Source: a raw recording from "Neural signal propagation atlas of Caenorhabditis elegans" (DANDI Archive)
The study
The authors activate single head neurons of C. elegans one at a time with light while imaging calcium across the head, to ask how activity propagates from each neuron to others and how this compares with the anatomical wiring.

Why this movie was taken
It is one excerpt from a collection covering 113 wild-type-background animals, not chosen for its content; it may be uneventful. Worm 59 (L4, strain AML462) is immobilized but awake; its neurons express nuclear GCaMP6s (brighter = more calcium) and the light-activated actuator GUR-3/PRDX-2. Left: fluorescence; small spots are neuronal nuclei, much larger blobs probably are not neurons. Right: dF/F against the first 7 s, orange up, blue down, saturating at ±100%, each frame averaged with the one before. A two-photon pulse is aimed at neuron ADEL at 7.5-8.0 s; a ring marks the aim (58% from left, 54% from top of each panel) from 3 s before and is red during the pulse. A green ring is also present in the last frame. Each frame is a maximum projection of about 25 planes, 2 per second, 0-58.99 s, so depth is lost. Motion and bleaching are uncorrected: movement gives paired orange and blue edges, and a flash only during the pulse can be laser artefact. Scale and orientation are not recorded.

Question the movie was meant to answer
Does calcium change in the targeted neuron or in other neurons around the pulse and, if so, where, when and in which direction?

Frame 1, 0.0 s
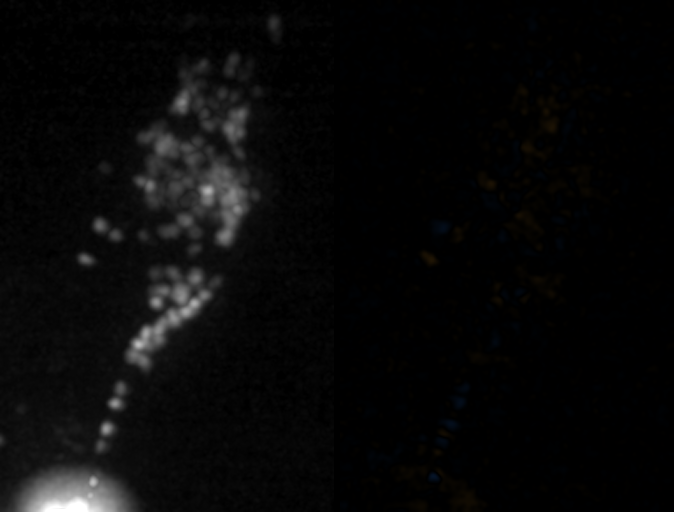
The system is the head nervous system of an awake, immobilized L4 worm. Its neurons sit in ganglia around the pharynx and nerve ring, seen here as a dense crowd of nuclei. A smaller posterior group follows, then a chain of nuclei that probably belongs to the retrovesicular ganglion and ventral cord, so the nose likely lies at the opposite end. The huge bright body beyond the chain is probably non-neuronal.

Worm neurons communicate through chemical synapses, gap junctions and diffusing peptides and monoamines, mostly with graded voltage changes. Depolarization opens calcium channels, and nuclear GCaMP6s reports the resulting calcium, somewhat smoothed and delayed.

The pulse will target ADEL, in the group just behind the main crowd. In other work, ADEL is a dopaminergic mechanosensory neuron of the anterior deirid. Light acting through GUR-3/PRDX-2 should depolarize it, and the test is whether its partners rise, fall or stay unchanged.

For now the network is near its unstimulated baseline: dF/F is faint and scattered, with no coordinated rise or fall. The baseline includes this moment, so small values are expected, and the alternating signs along the cord suggest slight movement. Unequal nuclear brightness may reflect expression or depth as much as calcium.

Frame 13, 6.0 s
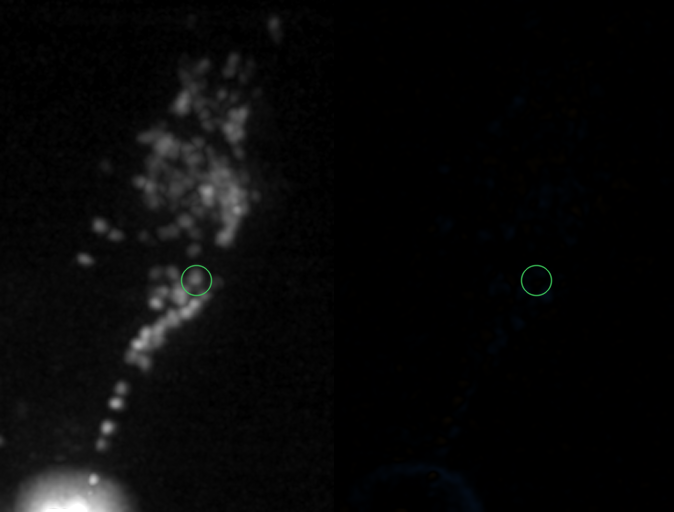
The head network stays at rest over these six seconds, with no neuron showing a sustained calcium rise or fall. The faint dF/F changes sign from moment to moment, and the present slight dimming runs through much of the head and also outlines the large, probably non-neuronal body. A shift shared with that body points to small movement, focus or bleaching rather than synaptic inhibition.

ADEL, now marked at the front edge of the posterior group, also stays near its baseline. The pulse is still 1.5 s away, so its GUR-3/PRDX-2 has not yet been driven by the targeted light. This interval lies inside the 7 s baseline, which favours small values and could hide steady activity, since a neuron that is constantly depolarized would also read as zero. The quiet does mean that a large, lasting change after the pulse would stand out. The close packing of nuclei around ADEL means a rise there could also include neighbours.

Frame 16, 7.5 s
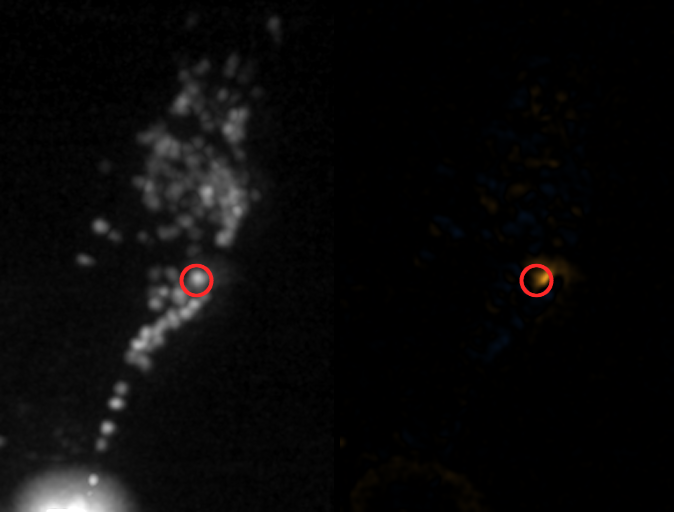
ADEL's position brightens abruptly as the pulse arrives, but this cannot yet be called a calcium response. The two-photon light should be engaging GUR-3/PRDX-2, and depolarization could let calcium in. The same light can also excite GCaMP6s directly, adding fluorescence with no calcium change. The targeted nucleus, flat at 7.0 s, is now clearly brighter, and its rise is off-centre in the ring with a diffuse haze reaching beyond the ganglion into a region without distinct nuclei. That haze favours at least some laser-driven light over calcium confined to a nucleus. What remains after the pulse will separate the two. Averaging with the preceding frame probably understates the jump.

No other neuron shows a convincing response. The faint, mixed rises and falls in the main crowd, and the brighter rim of the large body, were already present at 7.0 s, so they predate the stimulus and probably reflect slight movement or focus shift rather than signals from ADEL.

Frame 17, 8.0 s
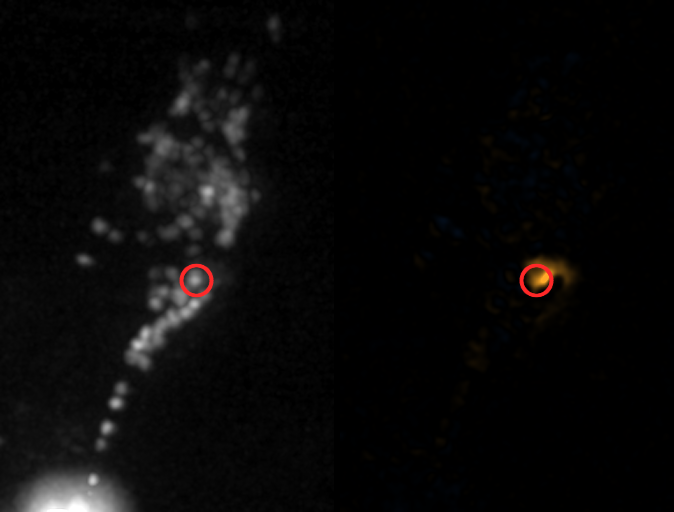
ADEL's position stays bright to the end of the pulse, but the light is still on, so laser excitation of GCaMP6s and calcium entry through GUR-3/PRDX-2 signalling cannot yet be separated. The dF/F peak looks stronger and wider than at 7.5 s, yet the targeted nucleus itself looks slightly dimmer in fluorescence. The apparent growth therefore comes at least partly from averaging two pulse frames instead of one, and is not good evidence that calcium is still climbing. The haze has strengthened into an arc over tissue without distinct nuclei, where a nuclear sensor should report little, which again favours stray or laser-driven light for that part.

No partner neuron has visibly answered. The main head ganglia keep only mixed flicker, and the posterior group's faint dimming has given way to weak brightening, as expected from small movement. Half a second is short for slow nuclear GCaMP6s, so a delayed synaptic or dopaminergic effect remains possible.

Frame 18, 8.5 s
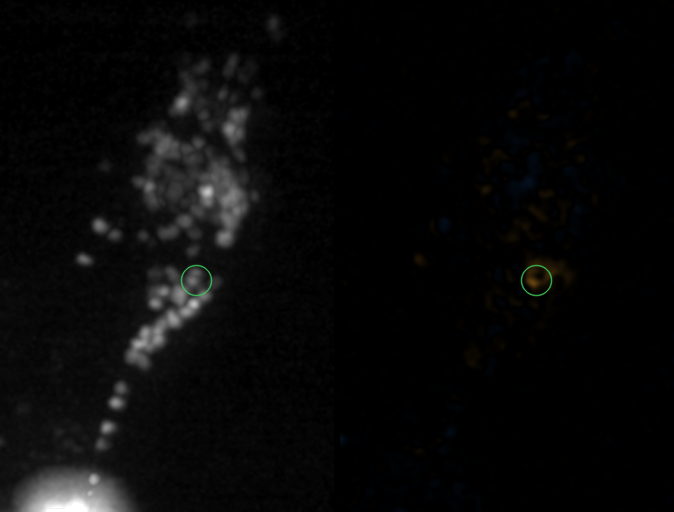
Most of the brightening at ADEL disappears as soon as the pulse ends, so it was probably laser-excited fluorescence rather than stored calcium. GCaMP6s releases calcium slowly, and a nuclear signal usually outlasts its stimulus by seconds. Here the targeted nucleus looks dimmer in fluorescence within half a second, and the strongest part of the dF/F peak is now a dark gap. The haze over tissue without distinct nuclei has faded in step, as stray light would.

A weak rise remains on one side of ADEL, but this frame is averaged with the last pulse frame, so it could be carry-over. A small calcium response through GUR-3/PRDX-2 is still possible and should persist or grow if real.

A faint patch of dimming in the main ganglia is a little more coherent than before, but it sits among mixed rises and falls and is close to the usual flicker. It is too weak to call inhibition of a partner neuron.

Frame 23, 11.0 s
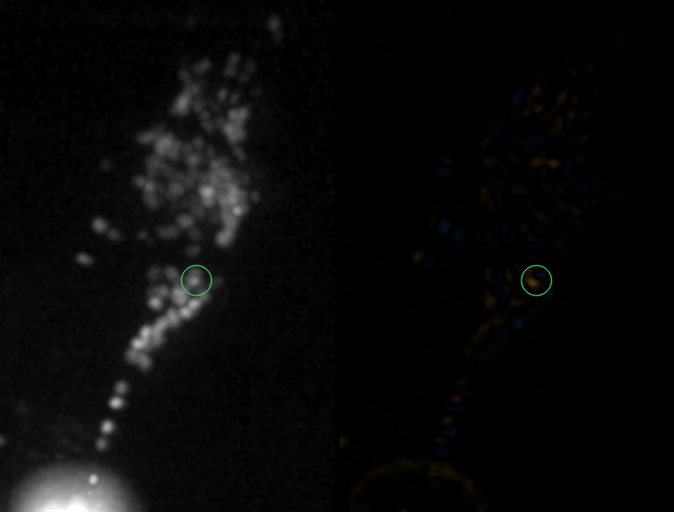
ADEL's position keeps a small, local rise for about three seconds after the pulse, which is the first evidence that could be a real calcium response. Averaging can carry pulse light forward only one frame, so the carry-over I allowed for at 8.5 s no longer explains it. The rise stays on the same side of the target while the large body's rim and the cord flip between weak dimming and brightening, and the haze is gone. Lingering calcium after GUR-3/PRDX-2 depolarization would fit. However, a dim patch now lies directly beside the rise, so a slight displacement of ADEL or a packed neighbour could also produce it. The signal is modest and does not clearly climb.

The dimming in the main ganglia has not lasted, weakening any case for inhibition there. Scattered weak rises replace it, but without a steady source nucleus, and the cord's alternating signs suggest movement. No partner convincingly responds yet.

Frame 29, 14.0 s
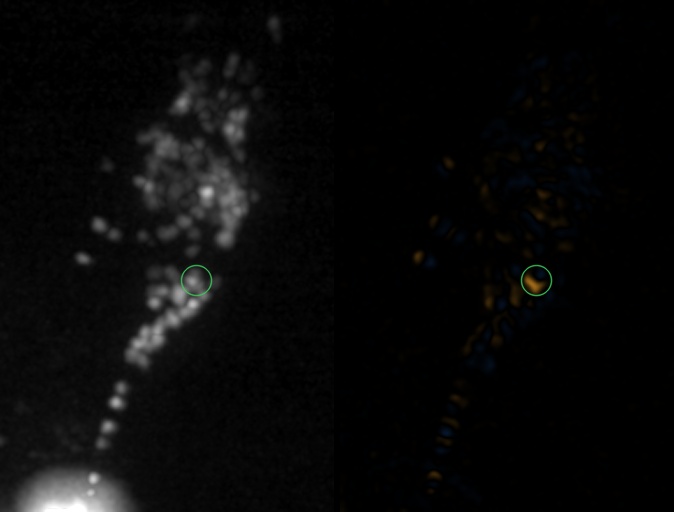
ADEL's position is now climbing, about six seconds after the pulse, which makes a slow calcium rise in ADEL or a touching neighbour more likely. The local signal stayed modest to about 12.5 s, then strengthened through 14.0 s into a crescent, with the nucleus in the ring looking somewhat brighter in fluorescence. Stray laser light cannot build up this late. Lasting GUR-3/PRDX-2 signalling that keeps ADEL depolarized could, with nuclear GCaMP6s adding its own delay.

Displacement is not excluded: the dim patch still sits opposite the crescent, and paired rises and falls along the cord and beside isolated lateral nuclei show the tissue has shifted. However, the rise has grown much more than the dim patch has deepened, which a simple shift explains less well.

No partner clearly follows. Weak brightening in the posterior group beside ADEL is mixed with dimming, and the main ganglia still flicker in both directions.

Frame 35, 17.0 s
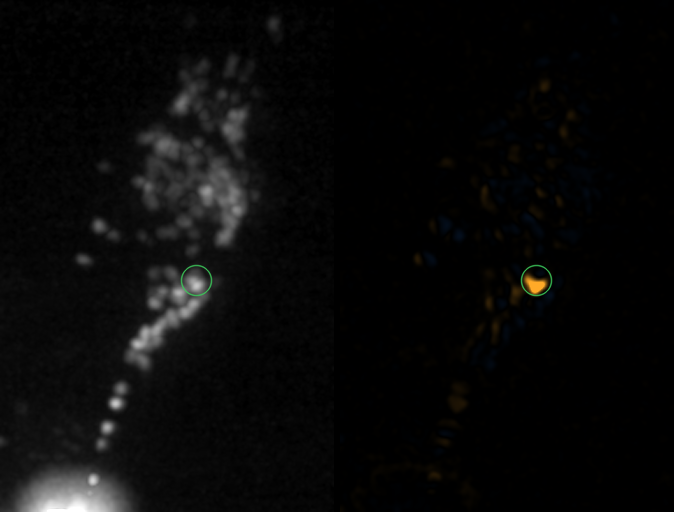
ADEL, or a nucleus touching it, is now in a strong calcium rise that is still building nine seconds after the pulse. The dF/F grows in nearly every frame and fills from a crescent into a broad patch reaching the +100% ceiling. Raw fluorescence around the aim, which is not clipped, is already about 2.3 times its resting level. Displacement now explains little: the dim patch opposite has faded while the rise grew, and the paired edges on the isolated lateral nuclei weakened.

This slow climb suggests that GUR-3/PRDX-2 signalling outlasts the light and holds ADEL depolarized, probably with voltage-gated calcium entry adding to it and slow nuclear filling delaying the readout. A spontaneous event in ADEL remains possible from a single trial.

One possible partner is emerging. A small, dim nucleus near the front of the head ganglia has brightened gradually since about 13 s, by roughly half, without a dim edge beside it. It climbs together with the target, as a driven neuron might, but it is so faint that slow focus drift could do the same. Weak rises elsewhere do not build with ADEL, and the large body's rim brightens briefly, then fades, as a focus shift would.

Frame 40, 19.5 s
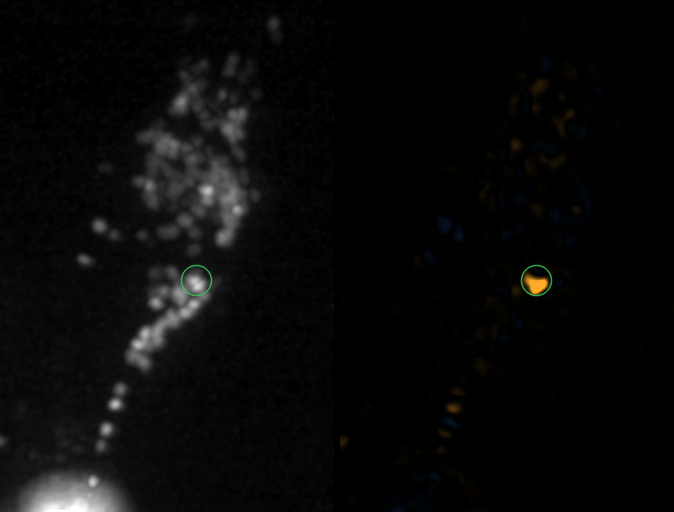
ADEL, or the nucleus overlapping it, holds its high calcium more than 11 s after the light ended, and the steep climb has slowed. The dF/F patch is clipped at +100%, but raw fluorescence levels off at about 2.6 times its resting value. Calcium entry probably now roughly balances removal, with lasting GUR-3/PRDX-2 signalling keeping the cell depolarized. GCaMP6s decay alone would probably give a fading signal. The bright spot is two-lobed, so two nuclei may be projected together and the source remains uncertain.

Two neurons in the anterior ganglia may be joining in. The small, dim nucleus near the front is now about 60-70% above its resting level, and a brighter nucleus at the front of the main ganglia has risen by 20-30% since about 16 s while the nucleus touching it stays flat. Both follow the target's climb rather than the pulse, which would fit a delayed synaptic, dopaminergic or relayed effect. Slow focus drift and coincident spontaneous activity are not excluded.

The isolated lateral nuclei show weak dimming, now without clear paired edges. A small calcium fall is possible, but focus drift or bleaching could do the same.

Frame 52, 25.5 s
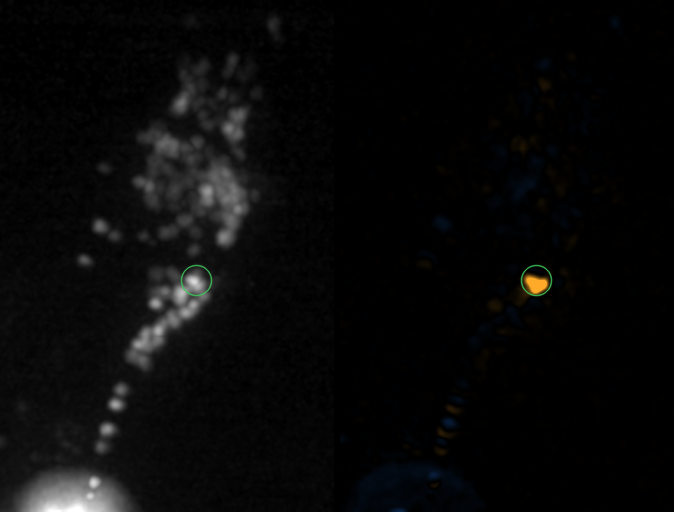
ADEL, or a nucleus overlapping it, stays at high calcium about 17.5 s after the light ended, with no clear recovery yet. The dF/F patch remains clipped, but raw fluorescence stays flat near 2.6-2.7 times rest from 20 to 25.5 s, so this is a true plateau and probably the top of the response. Sustained calcium entry balanced by removal fits best, probably because GUR-3/PRDX-2 signalling keeps the cell depolarized. Two lobes keep fixed positions while their relative brightness flickers, so small focus shifts probably sample two packed nuclei, or one uneven nucleus, differently.

The two anterior candidates diverge. The nucleus at the front of the main ganglia holds about 30% above rest throughout, while the small dim nucleus nearer the nose has passed its peak at around 18-22 s and is fading. Smooth rises lasting many seconds look more like calcium than flicker, but both are small, so slow focus drift still competes with a delayed effect of ADEL.

Faint dimming in the middle of the main ganglia comes and goes, as does that of the isolated lateral nucleus. The large, probably non-neuronal body also dims intermittently, so focus drift or bleaching remains at least as likely as inhibition.

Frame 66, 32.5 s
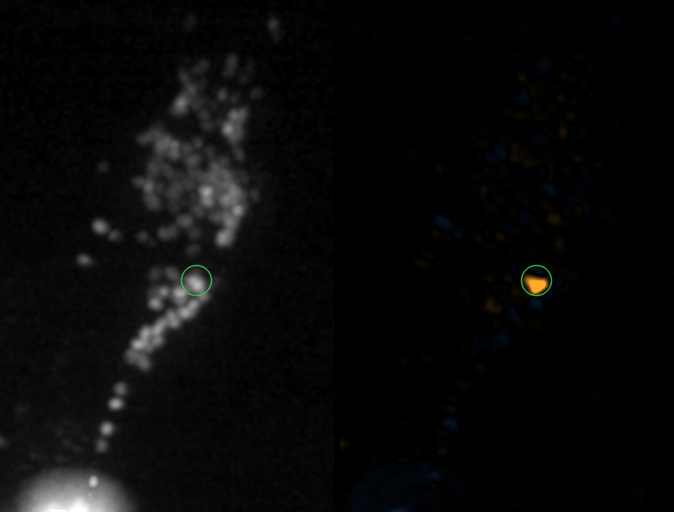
ADEL, or the nucleus overlapping it, still holds high calcium about 24.5 s after the light ended, but the plateau is starting to ease. The dF/F patch stays near its ceiling and has narrowed slightly, while raw fluorescence slips from about 2.6 times rest at 26 s to about 2.4-2.5 by 31-32.5 s. The other head nuclei keep their overall brightness, so general bleaching does not explain it. Calcium removal is probably beginning to exceed entry, perhaps because GUR-3/PRDX-2 signalling is fading or calcium channels are inactivating. The change is still small, and a dim patch on the anterior side shows that movement contributes.

The anterior candidates are also returning. The nucleus at the front of the main ganglia falls from about 30% above rest to about 10%, and the small dim nucleus nearer the nose comes down with it. Their rise and fall over some fifteen to twenty seconds resembles a transient response, but they recover sooner than the target does, and one trial cannot tie them to it.

Weak brightening in the posterior group beside ADEL around 28-30 s may be light spreading from the bright target, and the faint dimming of other neighbours is no stronger than that of the large body.

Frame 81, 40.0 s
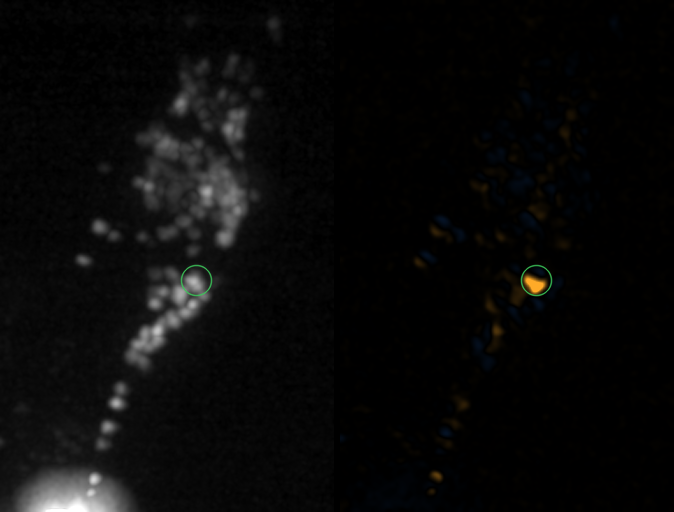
ADEL, or the nucleus overlapping it, is losing calcium slowly: the easing suggested at 32.5 s continues. The dF/F patch stays near its ceiling and hides this at the centre, but raw fluorescence, about 2.5 times rest at 33-34.5 s, is about 2.2 times by 40.0 s, 32 s after the light ended. The other head nuclei keep their overall brightness, so bleaching of the field is not the cause. Calcium removal probably now slightly exceeds entry, as expected if GUR-3/PRDX-2 drive is fading. The two lobes decline together, so a second overlapping nucleus could still be contributing.

The small change in the patch's shape probably reflects movement. By 40.0 s the isolated lateral nuclei and the cord show paired rises and falls again, as though the tissue has shifted sideways, and a dim patch sits beside ADEL's rise.

Weak brightening recurs in the posterior group near ADEL, and one nucleus farther back along it gains about a fifth after 36 s. These changes stay faint, are mixed with dimming and are shared by the cord, so the shift explains them at least as well as a partner response.

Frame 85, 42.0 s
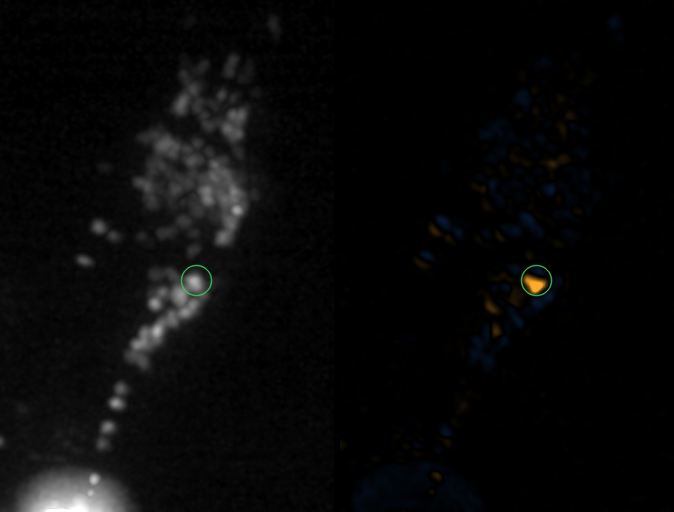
ADEL, or the nucleus overlapping it, still has high calcium 34 s after the light ended, but it continues to ease. The dF/F core is clipped, while its edge toward the isolated lateral nuclei falls below the ceiling. Raw fluorescence is now about 2.1 times rest, against 2.6-2.7 at the peak. Part of the drop in the frame at 42.0 s is shared, because the whole head dims by about 14% in that frame, but the longer decline is not. Removal probably outpaces calcium entry slightly.

A new change may be starting in the main ganglia. Two neighbouring nuclei near their anterior edge brighten from about 41.5 s and remain visible at 42.0 s even as everything around them dims. This is early, and movement is present, so persistence is needed before calling it calcium.

Elsewhere, one bright nucleus of the main ganglia dims from 41.0 s, partly recovers, then dims again, while a small edge nucleus looks brighter without a matching dF/F rise. The faint dimming that spreads by 42.0 s includes the posterior group and the large, probably non-neuronal body, so a focus shift explains it better than inhibition by ADEL.

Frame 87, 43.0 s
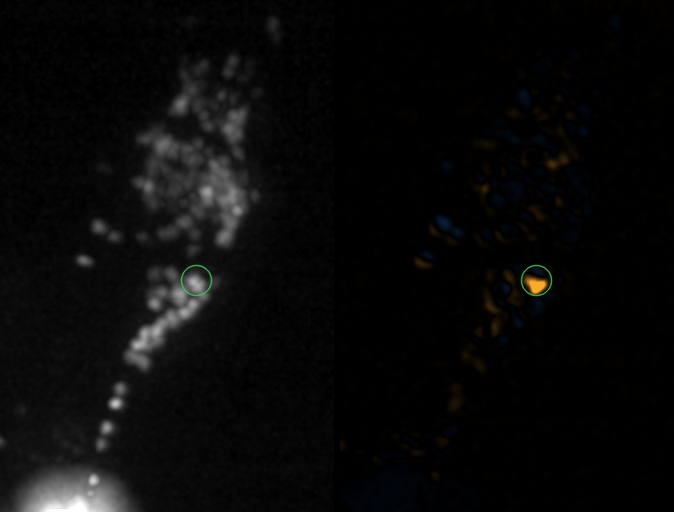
ADEL, or the nucleus overlapping it, remains well above rest 35 s after the light ended, at about 2.1 times its resting fluorescence. The clipped dF/F core makes it look steady, but the level is clearly below the peak, so the slow easing stands. The change in the patch's outline is a different matter: it has shifted more than shrunk, and the single raw spot at 42.0 s splits again into two lobes by 42.5 s. That is faster than nuclear calcium would plausibly reshape, so small focus shifts probably sample two packed nuclei, or one uneven nucleus, differently.

Two neighbouring nuclei near the anterior edge of the main ganglia are now brighter by about one third to one half. They keep this rise as the widespread dimming of 42.0 s recedes, without strong dim edges, so it may be calcium entering both cells. An onset about 33 s after the pulse makes direct drive by ADEL unlikely; spontaneous network activity or a slow relay fits better.

The other changes reverse within a second. The bright nucleus that had dimmed recovers as the small edge nucleus loses its brightness, which favours movement over inhibition.

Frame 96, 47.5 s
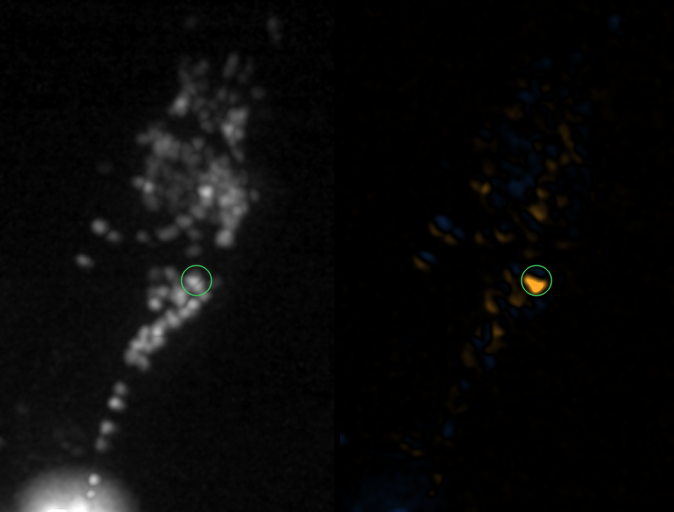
ADEL, or the nucleus overlapping it, is still well above rest 39.5 s after the light ended, at about 2.0-2.1 times its resting fluorescence, so it has given up over a third of its peak rise. The dF/F core stays clipped and its edges trade places with small movements, as the raw lobes blur and separate, but the overall level no longer matches the plateau of 20-25 s. Calcium removal probably exceeds entry only slightly, so some lasting drive from GUR-3/PRDX-2 or the cell's own channels must still be present.

The pair of nuclei near the anterior edge of the main ganglia gives the clearest transient away from the target so far. They reach about 75% and 45% above rest around 44-46 s, then fall to roughly 30-40% and 25-30% by 47.5 s. A rise and decay over a few seconds fits a burst of calcium, possibly spontaneous.

Farther back, a dim nucleus in the main ganglia just anterior to ADEL has gained nearly half its resting brightness by 46-47.5 s, and needs watching. A nucleus in the posterior group flickers with the cord, as movement would produce, and faint dimming in the middle of the main ganglia accompanies that of the large body.

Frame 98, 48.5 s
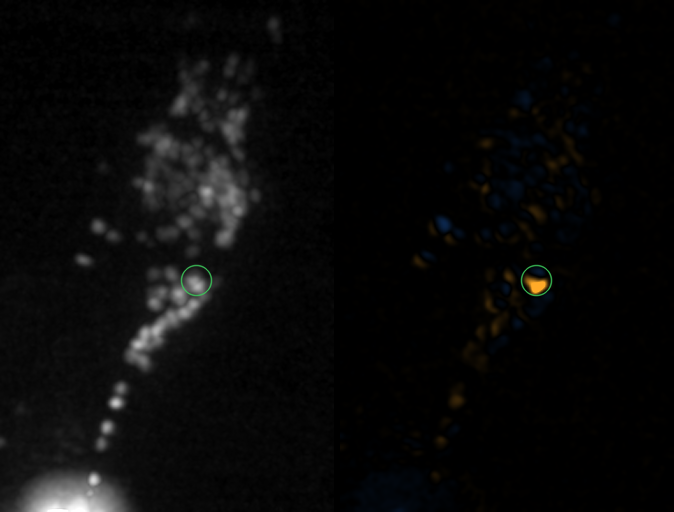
ADEL, or the nucleus overlapping it, remains at about twice its resting fluorescence 40.5 s after the light ended. The dF/F core remains clipped, but the edge toward the isolated lateral nuclei, saturated at 47.5 s, has softened again by 48.5 s. This back-and-forth fits small movement, or two packed nuclei sampled differently, superimposed on the slow decline from the peak. The raw nucleus changes just as quickly, showing divided lobes at 48.0 s and then a rounder spot at 48.5 s.

Other neurons show only modest signals. The pair near the anterior edge of the main ganglia stays about 25-35% above rest after its transient, and the dim nucleus just anterior to ADEL stays about 40% up. Their lateness argues against direct drive from the pulse.

The weak rise in the posterior group right beside ADEL fades within this second, while the cord flips toward weak brightening. The most anterior of the isolated lateral nuclei looks more dimmed than brightened, but its paired edges persist, so displacement still explains it. Faint dimming in the middle of the main ganglia continues alongside that of the large, probably non-neuronal body, so inhibition remains unsupported.

